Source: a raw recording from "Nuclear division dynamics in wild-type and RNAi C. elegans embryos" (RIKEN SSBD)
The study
A collection of 3D time-lapse DIC recordings of early C. elegans embryos, either wild type (N2) or with one gene silenced by RNAi, made to measure nuclear division dynamics.

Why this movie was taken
It is one recording of many, of a single embryo after RNAi of cco-2 (listed as Y111B2D.h); the record holds another cco-2 RNAi embryo and wild-type embryos. It was not chosen for what it shows and may be uneventful. Imaging is label-free DIC, so there is no fluorescent marker and grey levels do not report a molecule. The six panels (three across, two down) are six focal planes of the same embryo at the same time, 3.5 µm apart, in reading order; a nucleus can pass from one panel to the next. Scale 0.158 µm per pixel. There are 179 frames, 40 s apart, from 0 to 118.7 min of recording; time since fertilisation is not recorded, and anterior is not marked. Each frame was shrunk and divided by its median brightness, so overall brightness changes cannot be interpreted. Nineteen frames are missing and appear black. How and when RNAi was applied, and how strongly the gene was silenced, are not stated.

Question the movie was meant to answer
When, where and in what order do nuclei divide in an early embryo after cco-2 RNAi, and does this differ from wild type?

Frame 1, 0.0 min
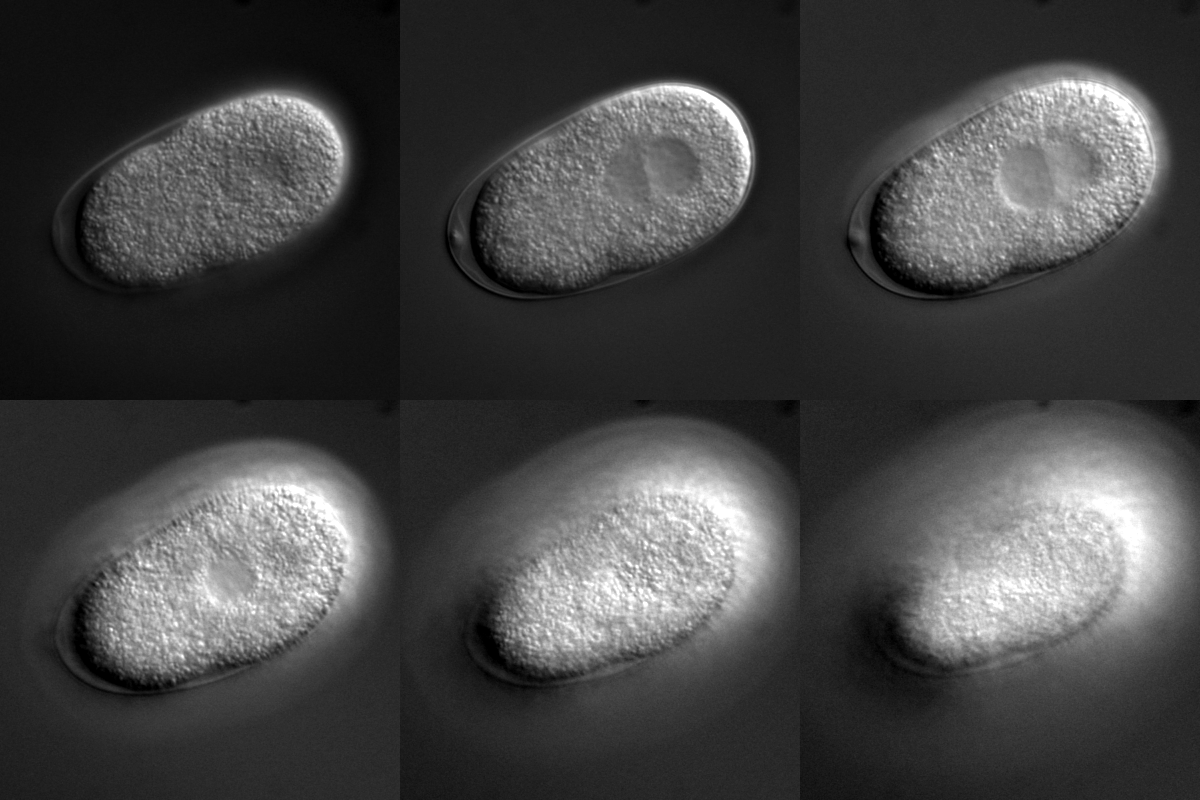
This is a one-cell C. elegans embryo inside its eggshell, with the egg and sperm pronuclei pressed together but not yet divided. In DIC, yolk and other granules make the cytoplasm rough, while the pronuclei exclude them and show as two smooth discs sharing a flat border. They lie at slightly different depths, one sharpest in the second plane and the other in the third and fourth.

In wild type, sperm-derived centrosomes nucleate microtubules that draw the egg pronucleus to the posterior sperm pronucleus. The pair then centres and rotates, and PAR polarity pulls the spindle off-centre, producing a larger AB and a smaller P1 that divide in a fixed order. Here the pair sits well off-centre, so the nearer end is probably posterior and the more central pronucleus probably maternal. A small body in the shell gap at the opposite end, possibly a polar body, would fit. The shallow indentation on one side is probably a relaxing pseudocleavage furrow, a product of cortical actomyosin contraction.

cco-2 encodes a subunit of cytochrome c oxidase, the terminal complex of mitochondrial respiration. The experiment asks whether reducing it alters division timing or order. Fertilisation and pronuclear meeting have evidently succeeded, but knockdown strength is unknown.

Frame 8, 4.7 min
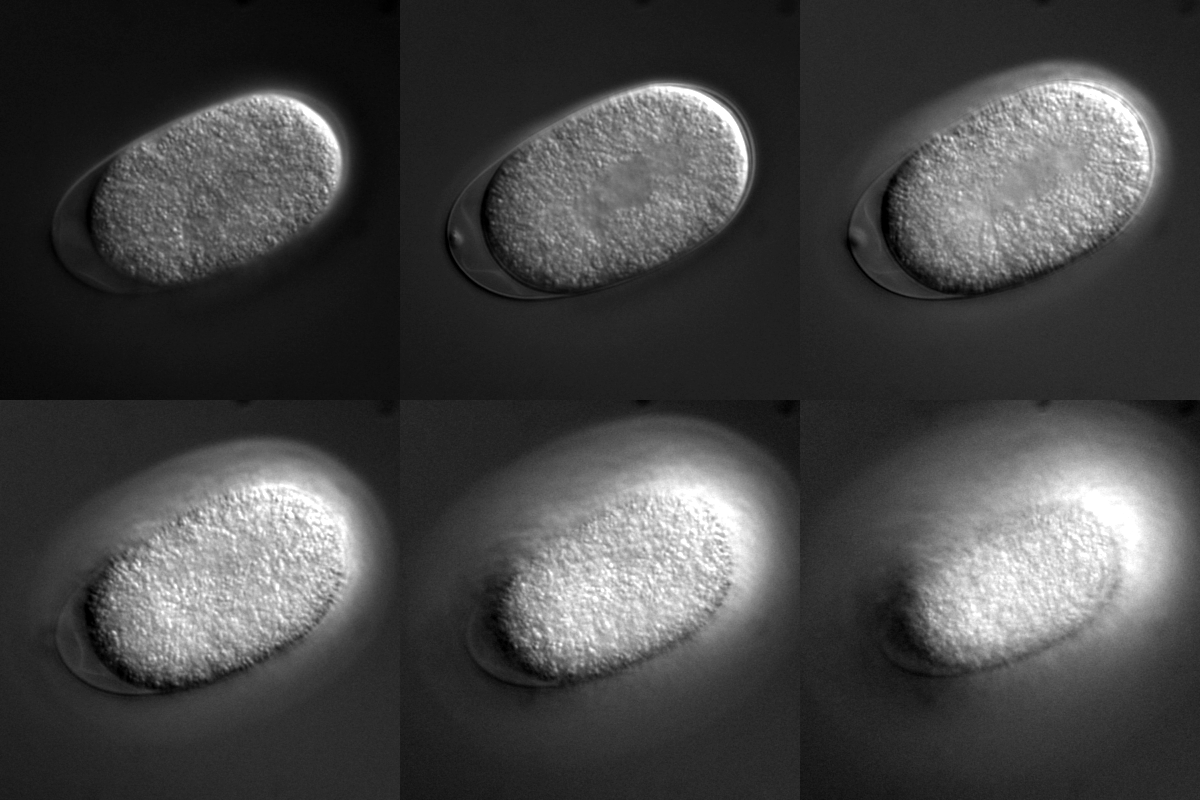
The zygote has entered its first mitosis. At 0.7 min the two pronuclei still share a clear border off-centre; by 2.0 min the pair has travelled close to mid-embryo with its nuclear outline still intact. By 3.3 min the crisp discs are gone, replaced by a smaller, fuzzy clear region, so the nuclear envelopes broke down between 2.0 and 3.3 min. By 4.7 min this region lies near mid-embryo and is drawn out along the long axis, with radial streaks in the granules toward its ends. The streaks are probably astral microtubules excluding yolk, so a bipolar spindle seems to be in place, around prometaphase or metaphase. Chromosomes cannot be resolved and no separation is visible.

The pair therefore centred before breakdown, probably pulled by dynein acting on centrosomal microtubules. The cortical indentation has smoothed out, supporting a relaxing pseudocleavage furrow. The cell has also rounded and withdrawn from the shell at the presumed anterior, probably through cortical tension. Mitotic entry and spindle assembly therefore proceed after cco-2 RNAi.

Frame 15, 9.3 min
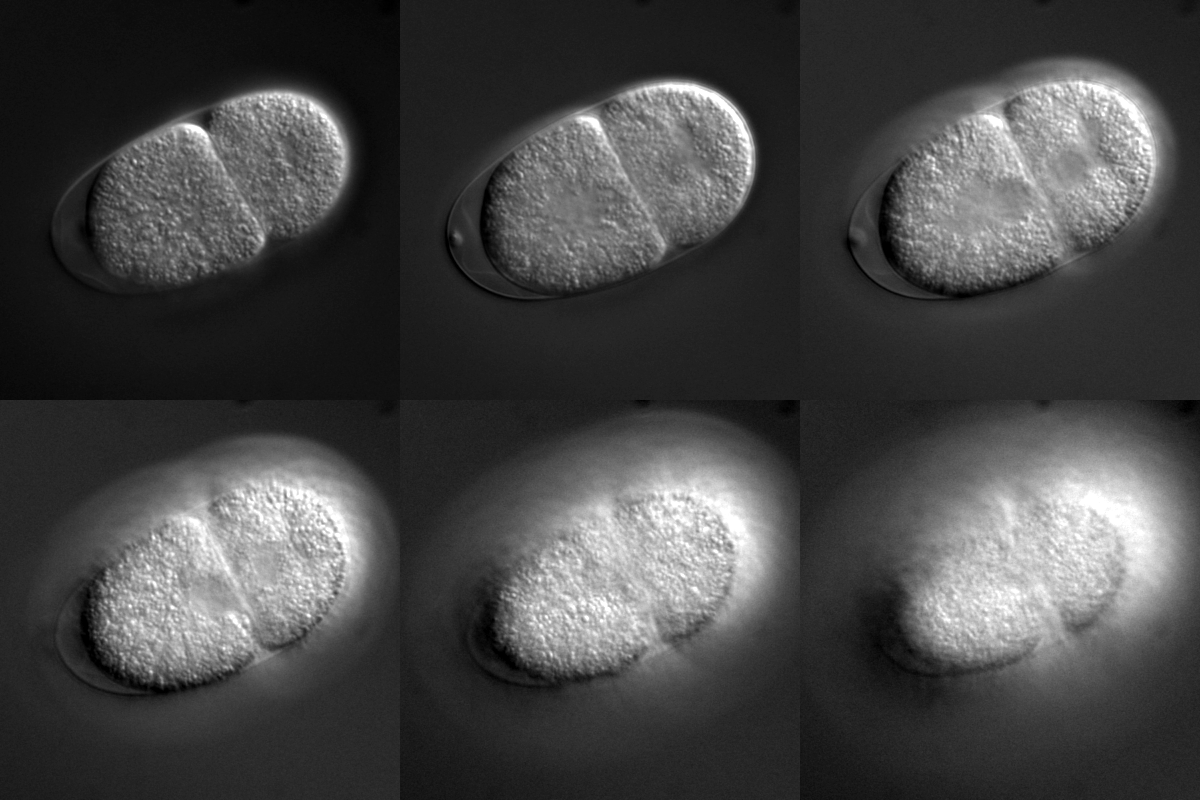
The zygote has completed anaphase and cytokinesis, giving two unequal daughters. By 6.0 min the spindle's clear zone is stretched along the long axis and the cortex begins to indent; by 6.7 min this zone is dumbbell-shaped, consistent with chromosome separation, and the furrow is deeper on one side. Asymmetric ingression is common in wild-type zygotes, where spindle signals activate RhoA and drive an actomyosin ring. By 8.7 min a partition crosses the cell, so closure finished during the unrecorded gap.

The larger daughter lies beside the shell gap and is probably AB, the smaller P1. This supports the earlier axis assignment and suggests that PAR-dependent spindle displacement still works. By 9.3 min smooth discs near the partition in both cells look like re-forming nuclei, with clear areas on their outer sides, probably centrosomal asters that exclude yolk. Both cells are therefore entering interphase; any respiratory deficit has not blocked this first division.

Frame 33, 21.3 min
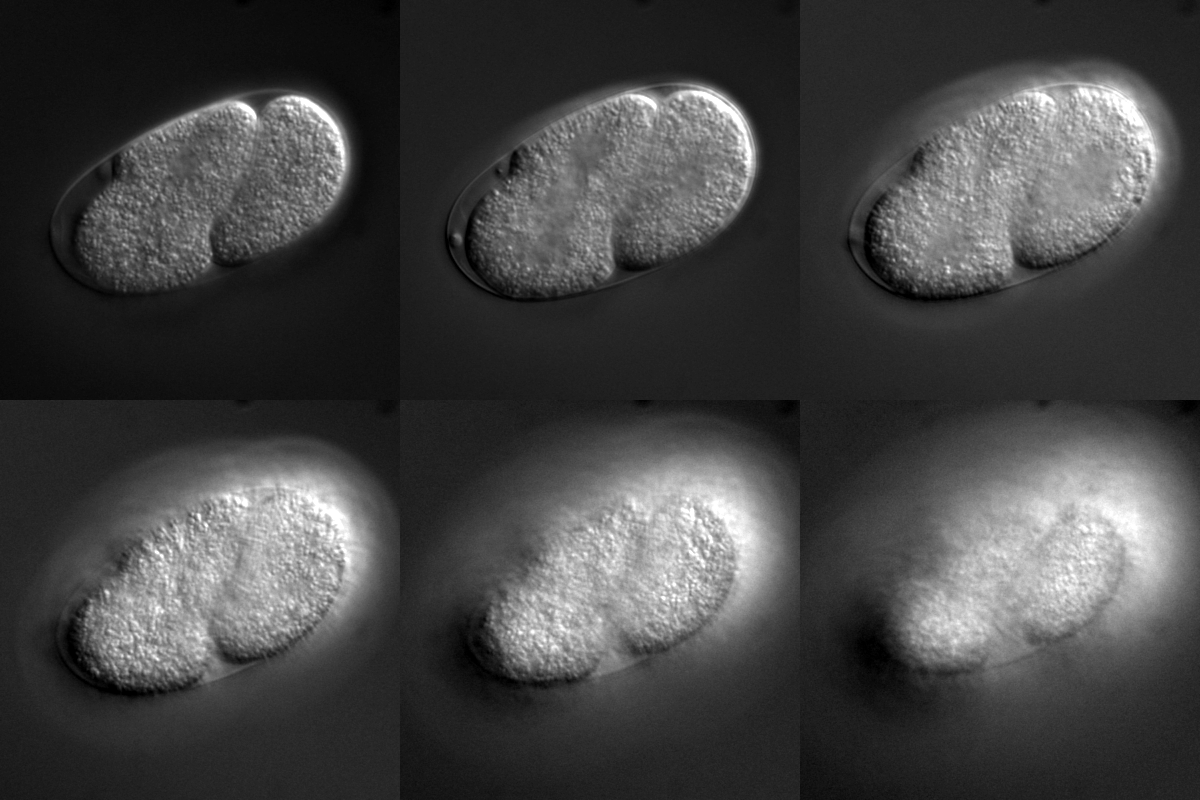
AB has entered mitosis ahead of P1 and is now in anaphase, beginning to cleave. Both interphase nuclei became round and distinct by 11.3 min, and AB's enlarged until 17.3 min. By 19.3 min AB's nuclear outline is gone while P1's remains sharp, so AB's envelope broke down first. AB also rounds up and bulges into P1, as expected from mitotic cortical stiffening.

By 21.3 min AB is stretched obliquely alongside P1, with clear areas toward both ends and a notch in its outer flank, probably the incipient furrow. No partition crosses it yet. In wild type, AB's spindle forms transversely and skews as it elongates inside the confining shell; that probably explains the tilt and P1's displacement. P1 now holds only a diffuse clear zone, suggesting recent envelope breakdown, roughly two minutes behind AB.

AB-before-P1 order, which in wild type depends on PAR-regulated cell-cycle factors and stronger checkpoint delay in P1, is therefore preserved here. Whether cycle length is altered needs wild-type comparison.

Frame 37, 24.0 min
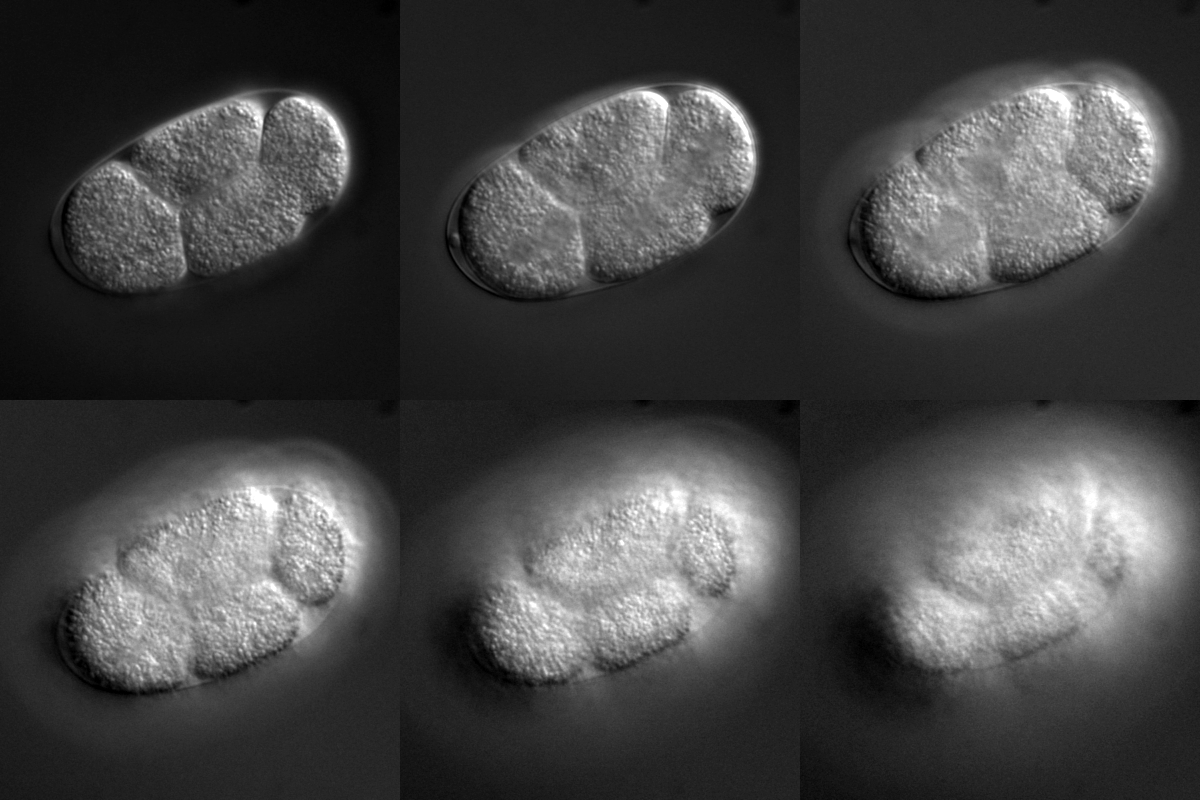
AB has finished cleaving, and P1 is now following with its own unequal cytokinesis, giving the four-cell layout. By 22.7 min a partition separates the anterior daughter, ABa, from the other, ABp, which lies along one flank. P1 then lengthens along the opposite flank at 23.3 min. By 24.0 min a deep notch, nearer its posterior end, marks off a small P2 from a larger EMS; the boundary is clear in deeper planes but not continuous in the upper ones, so closure may be incomplete.

P1's orientation matches wild type, where dynein pulling on cortically captured microtubules rotates its centrosome-nucleus complex onto the long axis. The off-centre cut suggests that P1 polarity still works. Confinement by the shell probably pushes ABp and EMS to opposite flanks, making those sides dorsal and ventral respectively. P1's furrow trails AB's by roughly 2.7 min, preserving the order. Clear areas in ABa and ABp are probably re-forming nuclei.

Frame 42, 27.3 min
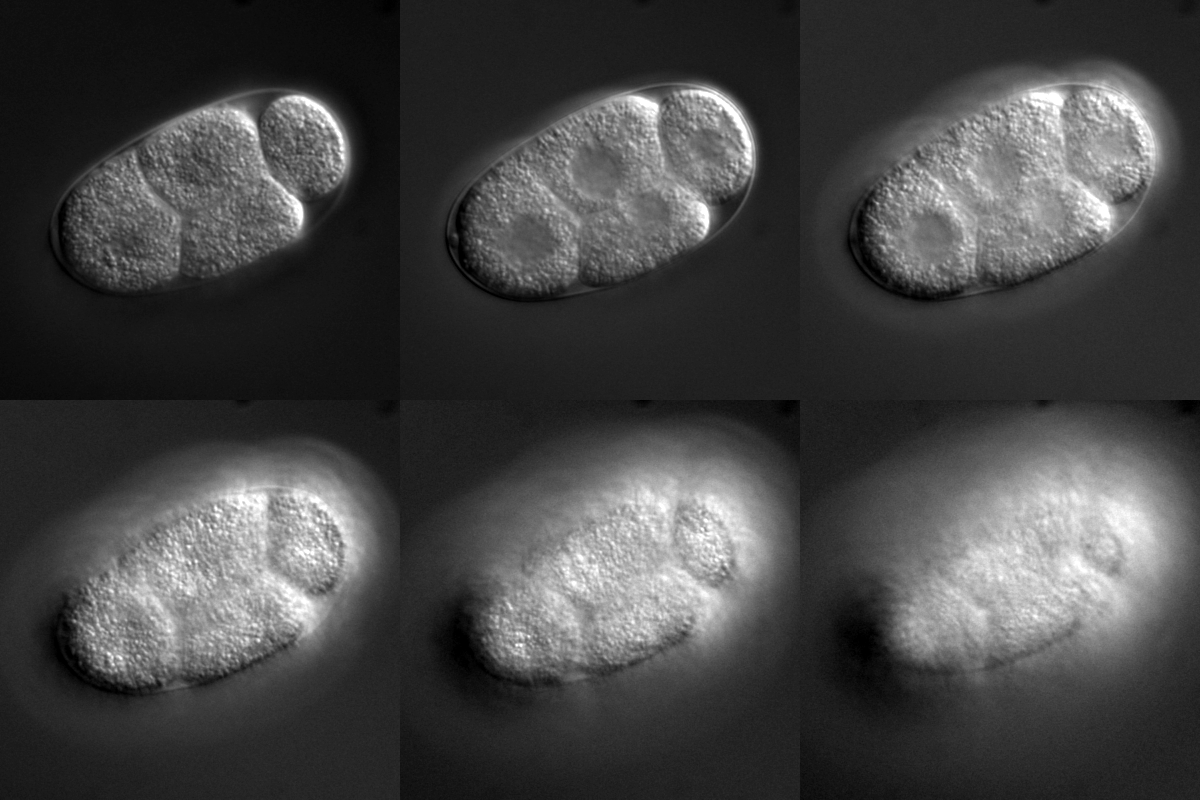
All four cells have left mitosis and are rebuilding interphase nuclei. P2 completes its separation first: at 24.0 min its boundary with EMS is incomplete in the upper planes, but by 24.7 min it is continuous there. P2 then rounds up, opening a small gap from EMS beneath the shell.

ABa's diffuse clear area becomes a defined nucleus by about 25.3 min, close to its posterior border. By 27.3 min it is larger, rounder and more central, probably swelling by nuclear import while microtubules centre it. ABp's nucleus follows a similar course. P2's clear zone is irregular until about 26.7 min and shows a rounder nucleus by 27.3 min. EMS also has a clear disc by 26.7 to 27.3 min, near its border with ABp and toward its P2-facing end, but its edge is fainter. The AB daughters thus keep their lead.

P2 now abuts both ABp and EMS. In wild type, these contacts carry Notch signalling to ABp and Wnt signalling to EMS; DIC shows the contacts, not the signals. Nuclear reassembly is not blocked after cco-2 RNAi.

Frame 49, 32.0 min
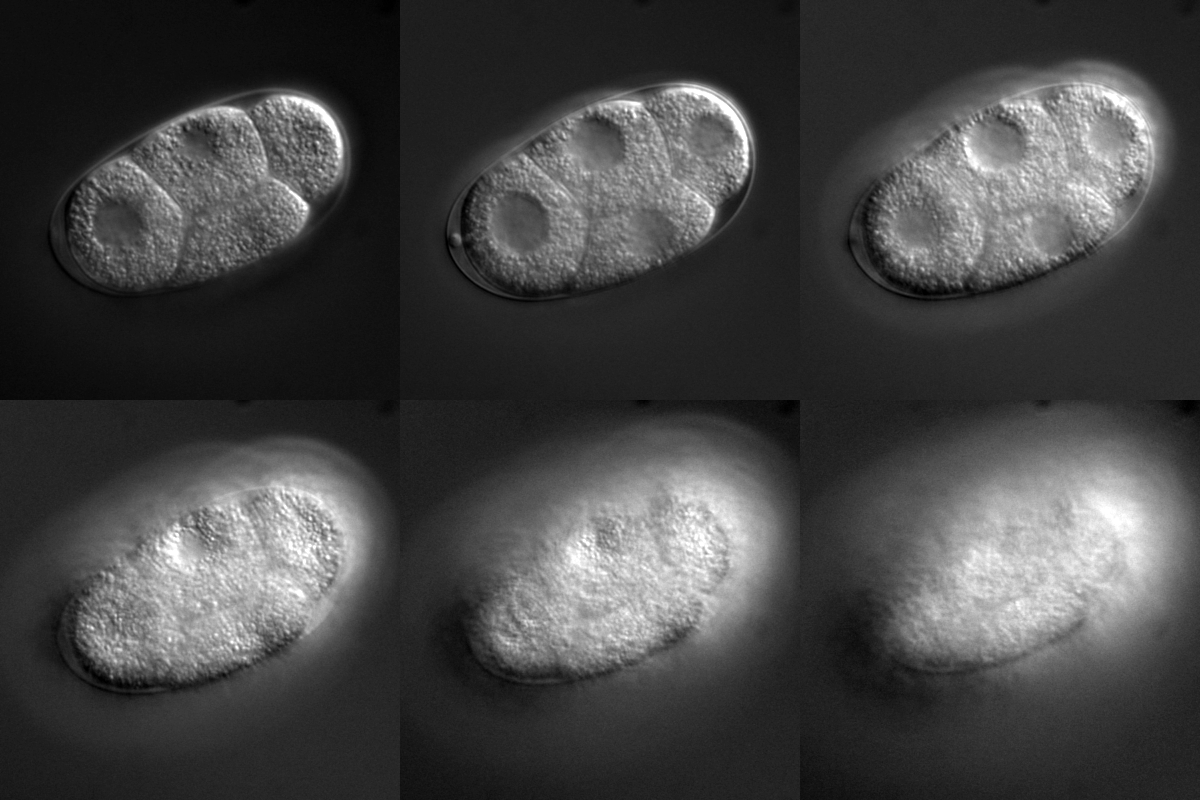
All four cells are in interphase, growing their nuclei and probably preparing for the next mitosis. ABa's and ABp's nuclei enlarge most and have sharp, intact outlines by 30.7 to 32.0 min. EMS's nucleus, still faint-edged at 27.3 min, is now clear, and P2's is smaller but well defined. Continued nuclear import probably drives the swelling, so the AB pair still looks more advanced.

The nuclei also move. ABa's becomes sharp in shallower planes, while ABp's shifts toward the outer flank and is clearest slightly deeper. EMS's sits toward its posterior, P2-facing end. Centrosomal microtubules probably position them; in wild type, P2 signals help orient EMS's spindle, but centrosomes are not resolved here.

P2 loses its rounded post-division shape and flattens against ABp, closing the dorsal gap beneath the shell and broadening that contact. On the ventral side a gap between P2, EMS and the shell persists. By 32.0 min, ABa has rounded and withdrawn from the anterior shell, probably through rising cortical tension before mitosis. No envelope has broken down yet, so division order in this round remains undecided.

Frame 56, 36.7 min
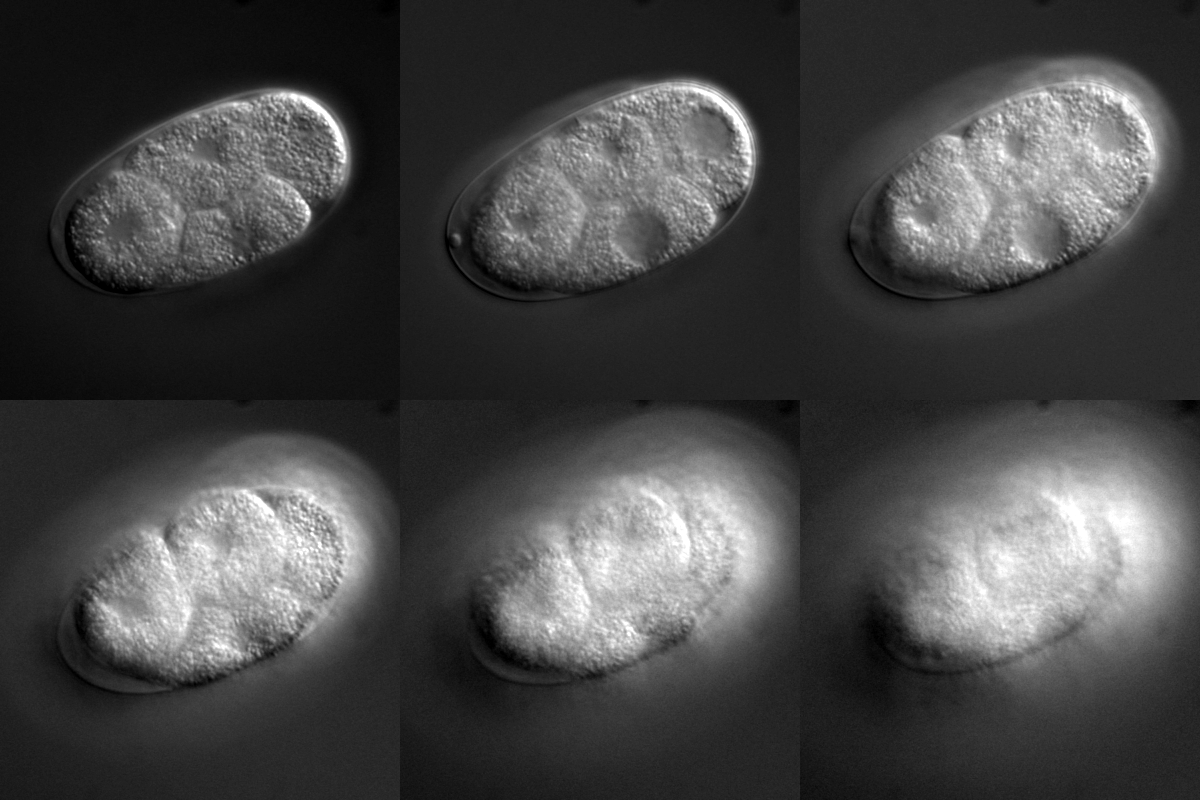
ABa and ABp have entered mitosis ahead of EMS and P2, extending the AB lineage's lead. Both AB daughters still have recognisable nuclei at 33.3 min. By 35.3 min ABa's is a small, fuzzy clear zone, while ABp's shrinks and is similarly diffuse by 36.0 min, so ABa's envelope may have broken down slightly first; the unrecorded gap hides the exact timing. EMS and P2 keep distinct interphase nuclei at 36.7 min, EMS's having moved forward from its posterior end.

Between 36.0 and 36.7 min, ABa and ABp abruptly become rounded and sharply bounded in the deeper planes, with a cleft between them, and ABa withdraws further from the anterior shell. Cortical stiffening and elongation through depth probably cause this. Wild-type AB daughters set their spindles roughly left-right, which would lie near the viewing axis here. ABa's clear zones in shallow and deeper planes fit such a spindle, perhaps in early anaphase, but separated chromosomes and a furrow are not resolved.

